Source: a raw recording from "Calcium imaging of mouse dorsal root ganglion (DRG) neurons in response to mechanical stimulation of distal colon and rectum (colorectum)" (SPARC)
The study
The authors record colorectal sensory neurons in mouse dorsal root ganglia (DRGs) from T12 to S1, to characterize their responses to mechanical and chemical stimulation of the attached colorectum and map where they lie.

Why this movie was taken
It is one of many routine recordings, not chosen for what it shows. It films a live ex vivo L1 DRG, still connected to the colorectum, from a male mouse (20.7 weeks, zymosan group). VGLUT2 sensory neurons express GCaMP6f, brighter when calcium rises. The file name suggests graded distension (probably 15 to 60 mmHg); onset times are not recorded. Top: widefield fluorescence, reduced in size. Bottom: the same field aligned, showing each spot's rise over baseline relative to its surroundings (black none, white 4%), lightly smoothed. It hides field-wide changes; focus shifts, movement or debris can light it up, and rings or crescents are probably dust. 175 frames, 0 to 34.8 s, one kept in 12, so brief events can be missed. Scale not recorded. Only a small share of the ganglion's neurons serve the colon.

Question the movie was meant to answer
Do any neurons in this ganglion change their calcium signal during the recording, and if so, which and when?

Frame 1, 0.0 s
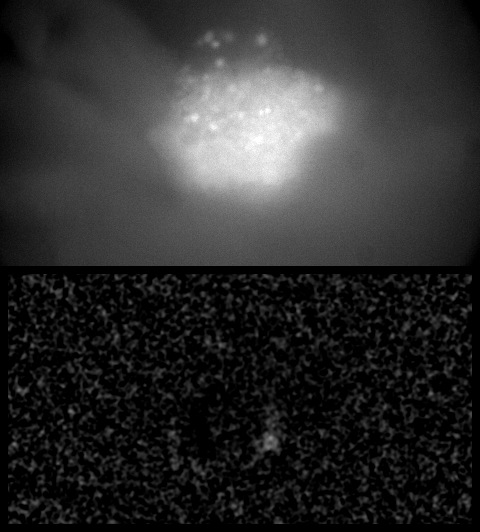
The L1 ganglion holds the cell bodies of sensory neurons whose peripheral axons run to skin, muscle and viscera and whose central axons enter the spinal cord; only a few serve the colon. When distension stretches the gut wall, mechanically gated channels depolarize the endings of colon afferents, and spikes travel up the axon. If they invade the soma, voltage-gated channels admit calcium, which GCaMP6f reports as a fast rise and a slower decay. In these ganglia the decay is quick enough to separate single spikes up to about 4 per second, while faster firing sums into a raised level (PMC6513768). Zymosan is used elsewhere to sensitize such afferents, but one ganglion cannot show that effect.

At this moment the ganglion looks mostly quiet. VGLUT2 neurons crowd together as a glowing mass, with a few distinct somata in it and along one edge. Their steady brightness reflects reporter level, resting calcium and focus as much as activity, and these bright somata show no clear rise over baseline. The exception is a weak, diffuse patch in the deeper-glowing half of the ganglion, opposite the edge with the separate somata. It is broader than the resolved cell bodies, so it may be one or more out-of-focus neurons with raised calcium, or a focus shift or early bleaching. Its time course should help decide; distension may not have begun.

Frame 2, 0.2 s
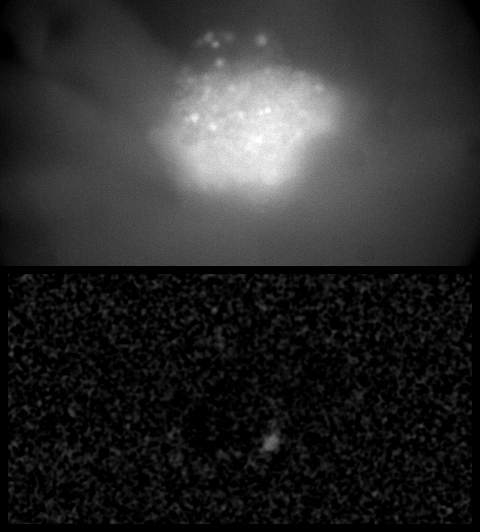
The ganglion stays quiet apart from the one patch in its blurred half, which persists for the 0.2 s between frames, only slightly weaker. Its outline is clearer, but it is still about two and a half times as wide as a sharply focused soma would be here. Either a strongly defocused deep neuron, several touching ones, or a local change in focus would fit; early bleaching of the whole ganglion would be broader.

If calcium is raised there, the cell was probably already active when recording began, since no onset is seen. In these somata GCaMP6f can separate single spikes up to about 4 per second (PMC6513768), so a single-spike transient should already be fading after 0.2 s. Near-constant brightness would need continued firing or a steady focus offset, but the signal is smoothed over neighbouring frames, so so short a persistence decides little. The sharply resolved somata, including those along the edge, show no clear rise yet, so nothing looks like a response to distension.

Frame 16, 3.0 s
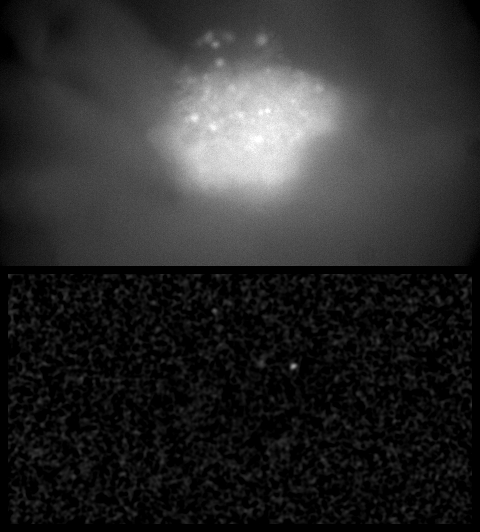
One neuron in the sharply resolved half of the ganglion raises its calcium twice, the second time more strongly. Its compact soma first brightens by about 2% from 0.6 to 1.2 s, sinks without fully recovering, then climbs again from 2.4 s and reaches about 4% at 3.0 s. A rise over several hundred milliseconds suggests calcium summing over repeated spikes on top of what the first, smaller burst left. Whether it grows, holds or decays will test this.

It is not quite alone. A second soma-sized spot, near the edge with the separate somata, also rises at 0.6 to 1.0 s, to nearly 3%, and fades by about 1.4 s, so another neuron probably fired a brief burst; a faint spot between these two cells shows at 3.0 s. The near-coincidence of the first rises could mean shared input or a small shift, but most bright neighbouring somata do not change. Without a recorded onset, distension-driven and spontaneous firing cannot be told apart.

The patch in the blurred half has meanwhile faded, but not smoothly: it dims by 1.6 s, recovers to about its starting strength around 2.2 s, then collapses within half a second. A single transient would only decay, so slight tissue movement or defocus is more likely, though repeated firing remains possible.

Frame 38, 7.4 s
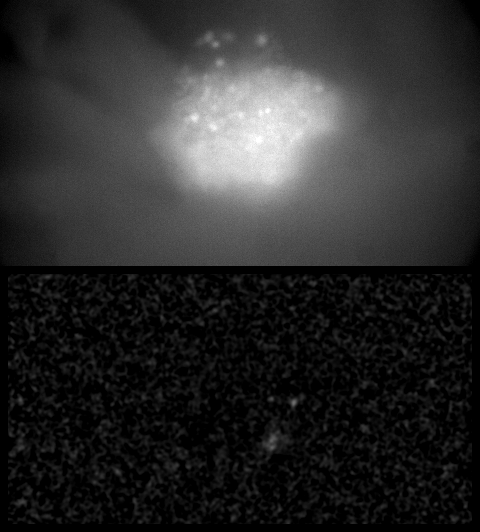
The neuron that was raising its calcium completes its larger transient: its soma stays lit to 4.0 s, fades from 4.2 s and is lost in the noise by 5.2 s. A compact rise and a fall over about a second fit a short burst of spikes, after which calcium is pumped out or taken up and GCaMP6f releases its bound calcium. With an earlier, smaller rise in the same soma, it is the best candidate so far for real activity, but this does not show that it serves the colon. The faint spot beside it, clearest at 3.2 s, fades over the same second, so that neighbour may have fired weakly too.

Two further neurons follow briefly. One soma near the resolved edge brightens at 6.2 s, reaches about 3% around 6.4 s and is gone by 7.0 s, a short transient while the surrounding tissue shows little haze. Another, on the blurred side of the core, lights from 6.8 s and is still strong at 7.4 s, with a fainter companion. A broad patch returns in the blurred half at 7.4 s, and fainter haze came and went from about 4 to 6.6 s on the flank and in the blurred half. Such shifting haze fits small tissue movements or defocus better than one cell, though deep neurons firing cannot be excluded. The ganglion shows no coordinated activation.

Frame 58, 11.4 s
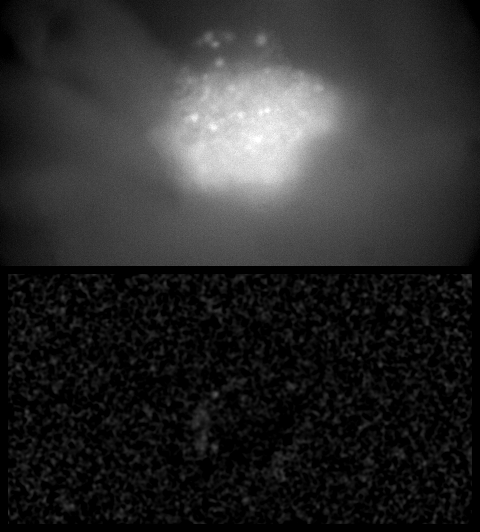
The neuron near the resolved edge that lit briefly at 6.2 to 6.8 s fires again. Its soma, in the same place, brightens by 9.8 s, peaks around 10.0 to 10.2 s at nearly 4% and is lost by about 10.8 s. Two short, similar transients some 4 s apart in one compact soma suit two brief spike bursts. The second overlaps a strong brightening of the blurred half, but the first came before that patch returned, so movement alone is a poor explanation for both. The cell on the blurred side of the core, lit since 6.8 s, is weaker at 8.0 s and lost by 8.8 s, so a brief transient there is now more plausible.

The ganglion also seems to shift slightly. The patch in the blurred half stays strong to 8.2 s, nearly vanishes at 8.8 to 9.0 s, rebuilds to a second peak around 10.2 s and is almost gone by 11.4 s. As it goes, a haze appears on the opposite flank, where the signal was unusually low at 8.0 and 10.0 s. This seesaw fits slight rocking or tilting that moves tissue in and out of focus, perhaps driven by bath flow or pull from the attached gut. Repeated firing by deep neurons is still possible, but would not by itself predict the opposite change across the ganglion. Two faint spots bordering the haze at 11.4 s have no believable time course. No sustained or group response to distension is visible.

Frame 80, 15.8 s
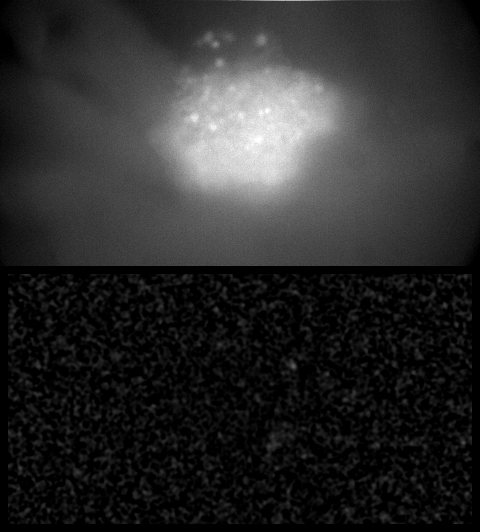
The neuron that fired at about 3 s fires again: a compact spot rises at exactly the same place. Its soma is already faintly raised from 13.8 to 14.4 s, climbs to nearly 3% by 15.0 s and dips by 15.6 s, without returning to baseline at 15.8 s. A climb over about a second fits calcium entering during repeated spikes, and the dip fits clearance as firing slackens. Return of the signal to one soma after ten quiet seconds makes a real, intermittently active neuron much more convincing than an isolated spot. It keeps its place while the surrounding haze collapses, which argues against focus alone.

The flank haze holds from 11.4 to 15.0 s, then largely vanishes by 15.8 s. Both flanks often brighten together around a dark core, so the earlier simple rocking reading needs correcting: a shift in depth or slight deformation of the whole ganglion fits better. A second soma-sized spot beside that haze also persists to about 15.4 s and disappears with it; it lies on an already bright, resolved soma, so refocusing is likelier than sustained firing. No group response to distension is visible.

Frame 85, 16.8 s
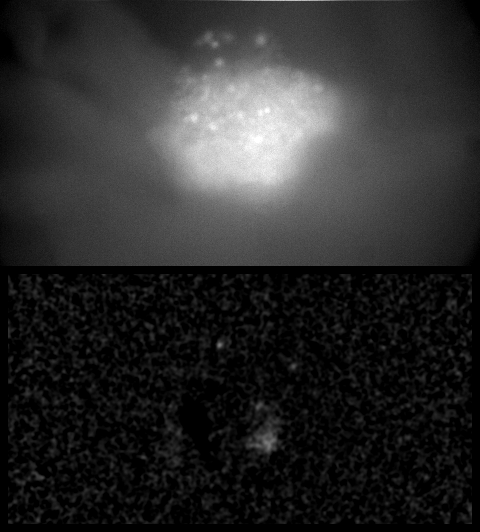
A second neuron, near the sharply resolved edge, is raising its calcium while the first fires again. Its soma sits where a spot lit briefly at 0.6 to 1.0 s, so this cell was probably active earlier too. It is faintly raised at 15.8 s, climbs through 16.0 to 16.6 s and is strongest at 16.8 s. This gradual climb suggests calcium summing over several spikes; no decay has been seen yet.

The neuron that lit up at 15.0 s does not simply recover. After its dip it rebounds from 16.0 s and by 16.4 to 16.6 s is almost as bright as before, then dims by 16.8 s. Renewed spiking before the calcium was cleared would give this second peak. The rebound overlaps the edge neuron's rise, so the two could share an input, although the second cell's climb continues as the first one falls.

The broad patch in the blurred half also grows, while a dark zone opens beside it from 16.6 s with faint haze beyond, and the ganglion steps sideways by about a tenth of a soma's width. The tissue is therefore shifting, and because both cells brighten during the shift, movement may contribute. Neighbouring bright somata do not light up, which argues against movement as the whole cause.

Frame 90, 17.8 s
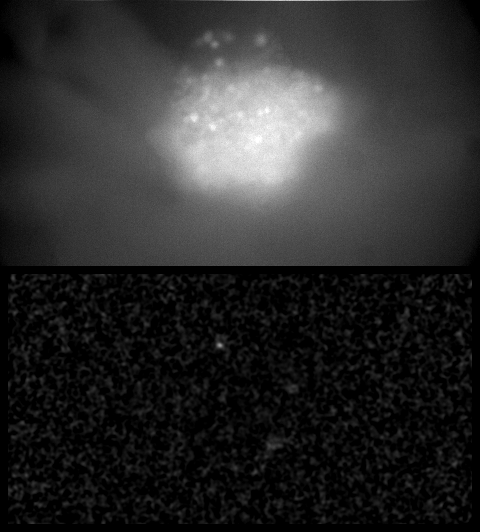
The neuron near the sharply resolved edge now has the strongest case for real activity in this stretch, because it holds its calcium high after the tissue settles. Its soma stays compact and lit in every frame from 16.8 to 17.8 s with no clear decay, at about 4% over baseline, while the broad patch in the blurred half shrinks and dims, especially after 17.2 s, and the dark zone beside it fills in. The previous note's worry that movement contributed is therefore weaker, since a focus artefact should have faded with the patch. A plateau of about a second probably means that continued spiking replaces calcium as it is cleared, although slow clearance could also prolong the signal. It fits a sustained input, but without a pressure record it cannot be tied to distension.

The neuron that lit up at 15.0 s fades into the noise by about 17.2 to 17.4 s, ending an episode of some three and a half seconds with two peaks. It fades although the ganglion keeps its shifted position, so its second peak was probably firing rather than displacement. The activity remains limited to single cells, with no group response.

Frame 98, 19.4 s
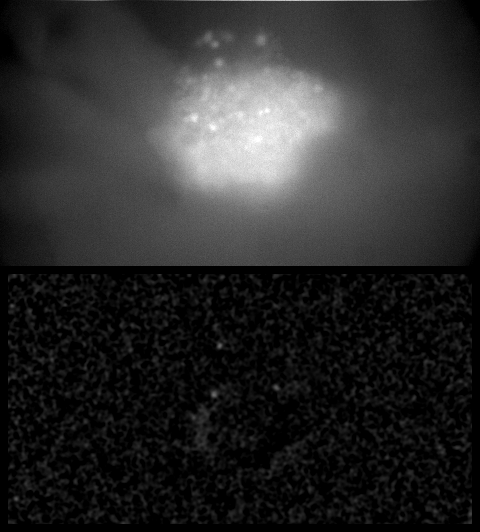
The neuron near the sharply resolved edge keeps its calcium raised for more than two seconds and may only now be starting to recover. Its soma stays compact and lit through 19.2 s, then is clearly dimmer at 19.4 s. It holds steady while the patch in the blurred half brightens at 18.4 s and vanishes by 18.8 s, so movement is an even poorer explanation. Repeated spiking over those seconds is probable, with entry now falling behind clearance, but one dimmer frame does not establish decay.

By 19.2 s the ganglion appears to shift or deform again: flank haze returns as a dark zone opens across the core. A soma-sized spot appears with it, on an already bright, resolved cell, so refocusing of that soma is likelier than firing, much like the earlier spot that vanished with this haze. Another small spot, toward the opposite flank, shows only at 19.4 s and is untested. No group response is visible.

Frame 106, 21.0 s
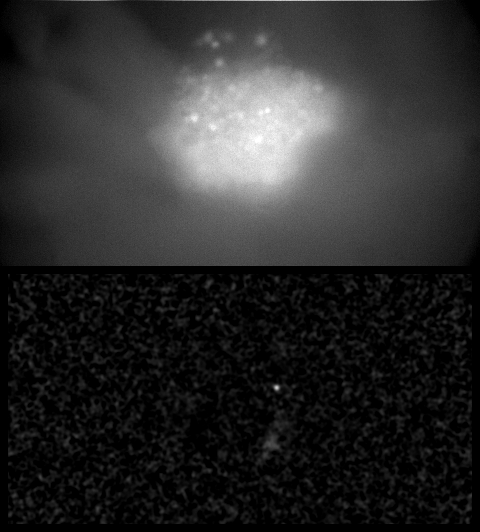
A neuron in the ganglion's core gives the strongest calcium response so far, almost certainly from a burst of spikes. It is the untested spot from 19.4 s: its soma climbs quickly through 19.6 and 20.0 s, is brightest around 20.2 to 20.4 s, near the 4% ceiling, and is only somewhat dimmer by 21.0 s. Calcium probably sums over closely spaced spikes, then begins to fall as firing slows or stops.

Movement cannot easily explain it, because the flank haze collapses between 20.4 and 20.8 s while this soma stays bright and compact. The spot beside that haze disappears with it, which strengthens the refocusing reading for that cell. The patch returning in the blurred half at 21.0 s looks like another shift.

The neuron near the sharply resolved edge is lost in the noise by 20.0 s, confirming its recovery after roughly three seconds. Activity thus passes from one cell to another with slight overlap, which could reflect different thresholds or unrelated firing; without pressure timing, neither can be tied to distension.

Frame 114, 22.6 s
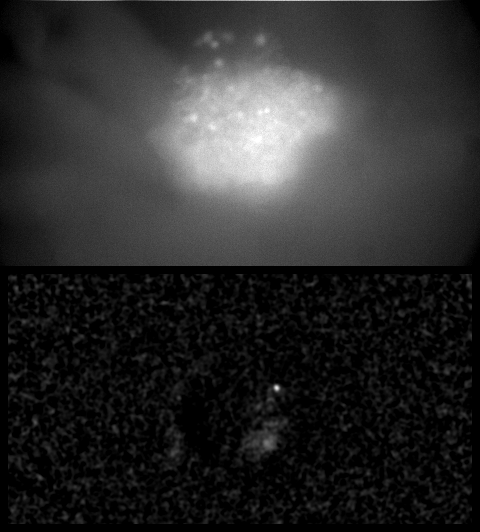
The core neuron probably fires again before recovering from its first burst. Its soma dims from 21.0 to 22.0 s and is weakest around 22.4 s, yet never returns to baseline, then brightens abruptly at 22.6 s to near its earlier peak. New spikes adding calcium to what remains would produce this quick rebound, and a stretch-activated afferent could fire in such successive bursts. However, the rebound is only one frame old and coincides with another tissue shift: the patch in the blurred half enlarges, a dark zone opens across the core and haze appears on the far flank. Movement may therefore exaggerate it; whether it outlasts the shift will test this.

A soma-sized spot beside this neuron appears at 21.6 s, is clearest at 21.8 s and fades by 22.4 s. It strengthens while the patch wanes, so a small transient in a neighbouring cell is plausible, though weak. Otherwise the ganglion shows no group response.

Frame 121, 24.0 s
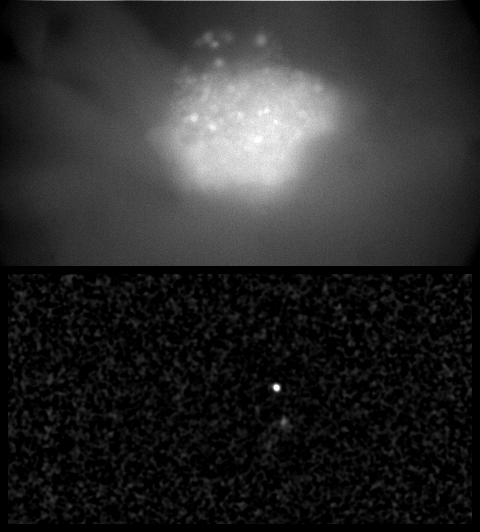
The core neuron really has fired again, and harder than before. Its soma keeps brightening after 22.6 s, reaches the 4% ceiling by about 23.0 to 23.2 s and is still there at 24.0 s. By then the flank haze and dark zone have gone, so the previous note's concern that movement exaggerated the rebound is much weaker. The soma now also stands out as a small bright point in the raw fluorescence. Calcium entry probably outpaces clearance during a longer or faster spike train, building on what the first burst left. The ceiling hides whether calcium is still climbing or has levelled off.

Such renewed, stronger firing would suit a mechanosensitive afferent under increasing stretch, but without a pressure record that is a guess. The blurred-half patch shrinks, returns as a streak from 23.2 to 23.8 s, then leaves a faint spot. This changing shape still favours tissue movement, though a deep cell could contribute. No other neuron clearly joins in.

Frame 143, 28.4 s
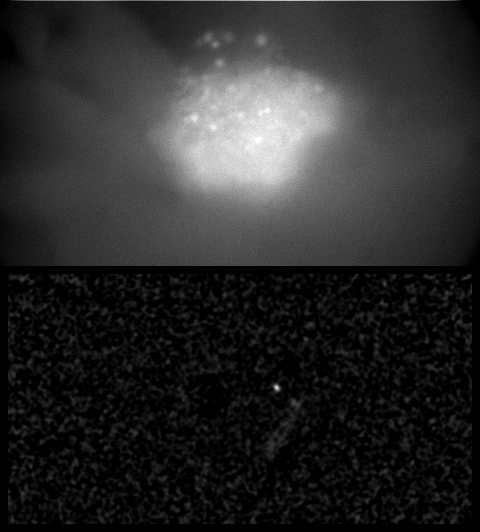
The core neuron passes its strongest firing and lowers its calcium in steps. Its soma stays at the 4% ceiling to about 26.2 s, and in the raw fluorescence holds at least 8% over baseline. By 26.8 s it has fallen to about 5%, then it partly recovers, to about 6 to 7% at 27.2 s, pauses there to 28.0 s and is clearly dimmer, near 4%, at 28.4 s, when it no longer stands out as a bright point in the raw fluorescence. Firing probably slackens, briefly picks up and then tapers, although the ganglion steps sideways at 27.0 to 27.2 s and may exaggerate the partial recovery. A larger calcium load may also take longer to pump out and release from mitochondria. The soma holds steady as flank haze comes at 24.8 s and goes by 26.2 s, so movement does not explain the plateau.

In the blurred half, a small spot keeps its place from 24.0 to about 28.0 s, even as haze and streak come and go. It is broader than a focused soma, so a weakly active deep neuron is plausible, overlapping the core neuron's strongest firing. A separate soma-sized spot appears at 27.4 to 28.4 s, at the head of the streak and on the cell that lit up at 7.4 s. It begins just after the sideways step, so refocusing is as likely as a second burst.

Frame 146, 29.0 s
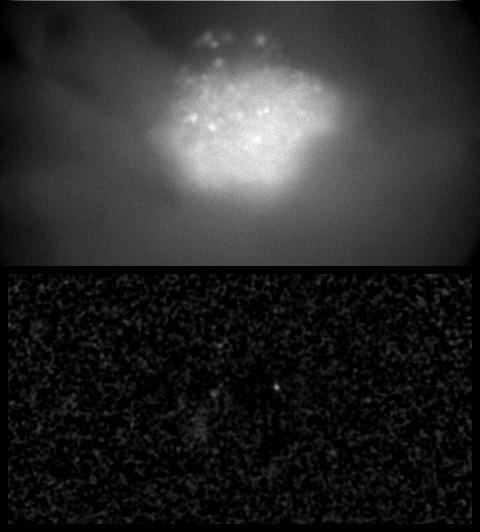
The core neuron goes on clearing its calcium, and no new burst interrupts the recovery. Its soma dims gradually from 28.4 to 29.0 s, from about 4 to 3% over baseline, which supports the earlier reading that firing is tapering or has stopped while pumps and mitochondria remove the load. It is still clearly above baseline, so a few residual spikes could be slowing the fall. The ganglion steps sideways by about a seventh of a soma's width near 28.9 s, so movement may make the drop look steeper, although the soma stays compact.

In that shift, the streak in the blurred half breaks up and is gone by 28.8 s, just as haze builds on the opposite flank. The soma-sized spot at the head of the streak goes with it; as it came and went with sideways steps, a second burst in that cell is unconvincing. A soma-sized spot beside the haze again lies on an already bright, resolved cell, probably refocused rather than firing.

The neuron near the resolved edge, which held its calcium high from 16 to 20 s, brightens again at 29.0 s in the same place. Renewed firing is plausible in a cell already shown to be active, but it appears with the shift and in only one frame so far.

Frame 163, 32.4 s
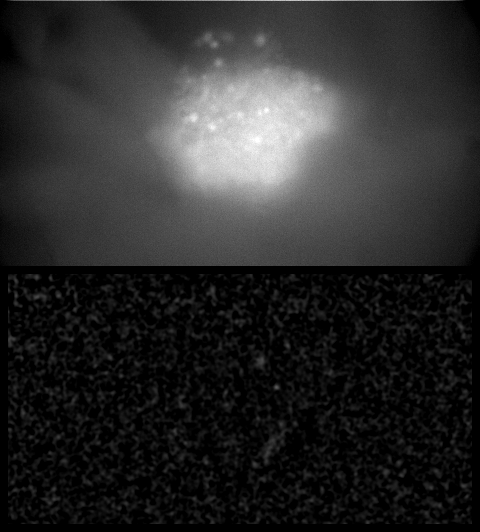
The core neuron probably fires a third, smaller burst, so the recovery described earlier was only a pause. Its soma dims further to about 29.4 s without reaching baseline, brightens by 30.2 s and peaks around 30.6 to 30.8 s at over 4%, then falls and is only faintly raised by 32.4 s. Renewed spikes adding calcium to the remainder, then being outpaced by clearance, fit this course. The flank haze vanishes as the rebound starts, so refocusing may have helped, but the ganglion makes no sideways step over this interval and the soma stays bright when haze returns at 31.2 s, which movement alone does not predict. Repeated bursts suit either a fluctuating stretch input or intrinsic bursting; no pressure record separates them.

The neuron near the resolved edge stays lit to about 29.8 s, drops out by 30.2 s and returns at 30.6 to 30.8 s before fading. Two weak rises at one soma while the tissue holds its lateral position make sparse firing plausible, though depth shifts could still contribute. A soma-sized spot nearer the core neuron shows at 29.6 s and again from 32.2 s, where a faint spot accompanied the 3.0 s transient; brief activity in one cell is possible. The returning streak in the blurred half suggests another tissue shift.

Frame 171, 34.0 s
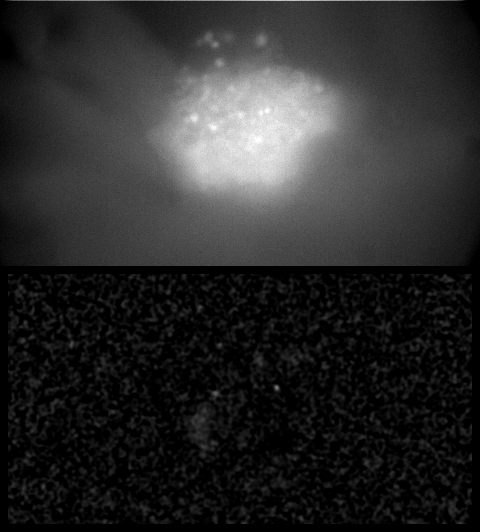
The core neuron, identified by its position, does not finish recovering. Its soma stays compact and weakly lit throughout, slightly brighter at 32.6 to 32.8 s, dimmer by 33.4 to 33.8 s and a little stronger at 34.0 s. Sparse residual spikes topping up calcium as it is cleared would explain this, although slow clearance could contribute. The last brightening is one frame old and coincides with a tissue shift, so a fourth burst is not established.

The soma-sized spot from 32.4 s, nearer the resolved edge than the core neuron, nearly disappears at 33.0 s, returns at 33.2 s, peaks at 33.4 s and then fades. Its rise falls between the loss of the streak in the blurred half and the return of flank haze, and starts before the ganglion steps sideways at about 33.6 s, so a brief burst in this neuron is now more plausible.

The neuron near the resolved edge also brightens again, from 32.6 to 33.4 s, and weakens by 33.6 s as the step begins. It is the same soma that held its plateau at 16 to 20 s, so another short burst is plausible, but weak. By 34.0 s haze, a dark zone and the spot beside the haze reappear together, again favouring movement and refocusing. No group response is visible.

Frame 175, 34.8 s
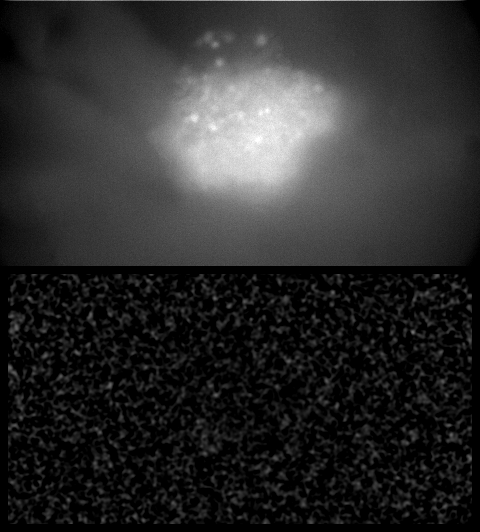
The core neuron sinks close to baseline as the recording ends, so a fourth burst is not supported. Its soma stays compact to 34.2 s, is dimmer at 34.4 s and is barely above the noise by 34.6 s, about 1% over baseline in the raw fluorescence. Calcium clearance with little or no new firing would produce this fall, but the flank haze and the spot beside it fade over the same 0.4 s, so tissue movement probably exaggerated both the last brightening and its loss. The grainier final frame hides whether a weak signal remains.

Over the whole recording, the core neuron gives the most convincing response, with repeated bursts from about 19.4 s, strongest around 23 to 26 s. Two other neurons are good candidates and each is active more than once: the one near the resolved edge (0.6 to 1.0 s, a plateau from 16 to 20 s, weak rises from 29 s), and the one that fired at 0.6 to 1.2 s, about 2.4 to 4.4 s and again from about 14 to 17 s. A third soma gave two brief transients, near 6.4 and 10.0 s. Other spots are weaker. Activity in so few scattered cells would suit sparse colon innervation, but without pressure timing none can be called distension-driven.

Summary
The L1 ganglion houses sensory neurons whose peripheral axons can reach the gut. Spikes that invade a soma open calcium channels, and GCaMP6f reports the entry; pumps and organelles then clear the calcium. Most VGLUT2 neurons showed no resolved change. A few fired intermittently, each in its own fixed place. One neuron rose at 0.6 to 1.2 s, from about 2.4 to 4.4 s and again, with two peaks, from about 14 to 17 s. A neuron near the resolved edge rose briefly at 0.6 to 1.0 s, climbed from about 16 s, held a plateau, recovered by 20 s and rose weakly from 29 s. Another gave two brief transients, near 6.4 and 10.0 s. A core neuron then dominated: it rose from 19.4 s, rebounded at 22.6 s, sat at the 4% ceiling (at least 8% in the raw fluorescence) from about 23 to 26 s, declined in steps, rebounded at about 30.6 s and was barely above noise by 34.6 s. Repeated spike bursts probably added calcium before the earlier load was cleared. Meanwhile the tissue shifted repeatedly, brightening the blurred half and one flank in turn. The activity was sparse and mostly staggered, with no group response.

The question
Partly answered. Yes, some neurons change their calcium signal. The core neuron is clear: just emerging at 19.4 s, saturated at 23 to 26 s, still bright and compact at 28.4 s, near baseline at 34.8 s. Good candidates are the edge neuron (about 16 to 20 s, including 19.4 s, with a brief rise at 0.6 to 1.0 s) and the cell lit at both 3.0 and 15.0 s; the cell lit at 6.4 and 10.0 s is a fair one. Weaker are the cell at 7.4 s, a neighbour touching the core neuron (21.6 to 22.4 s), a separate cell nearer the edge (3.2, 32.4 and 33.4 s) and a possible deep neuron (about 23.4 to 28 s). The flank spot at 11.4 and 19.4 s tracks haze, so refocusing is likelier. The movie cannot show whether any response follows distension: the group's published protocol uses 5 s pressure steps (PMC6513768), but their times here are unknown. Two candidates were already active in the first second. Brief, deep or ganglion-wide changes may be missed.

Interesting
1. The core neuron rebounds from incomplete recovery, its second rise being the largest. This could mean growing stretch, fluctuating gut tension or intrinsic bursting. I am confident of the second rise, less of the third at 30.6 s, though no sideways tissue step accompanies it. A cell at the same place also brightens in a shear recording of this ganglion, which would suit a muscular-mucosal afferent or spontaneous firing. Synchronized pressure records, repeated distensions and recording after cutting the nerve would separate these.

2. The edge neuron and the cell lit at 3.0 and 15.0 s are active more than once here, and somata at the same places brighten at other times in two other recordings of this ganglion, one with distension and one with shear. Ongoing or spontaneous firing may therefore explain them as well as stretch does. Confidence is good for identity by position, low for cause. An unstimulated recording of the same field and colon retrograde tracing would test it.

3. Blurred-half and flank brightenings recur and tend to alternate, and the ganglion makes small sideways steps, so it moves and probably deforms. The steps do not time each brightening, so changes in depth or local tilt are likelier for the haze. Gut filling pulling on the attached nerve is one guess; bath flow is another. Active gut contraction is less likely if the bath held nifedipine, as in the group's earlier preparation (PMC6513768). Filming the colon simultaneously or stopping flow would distinguish them.

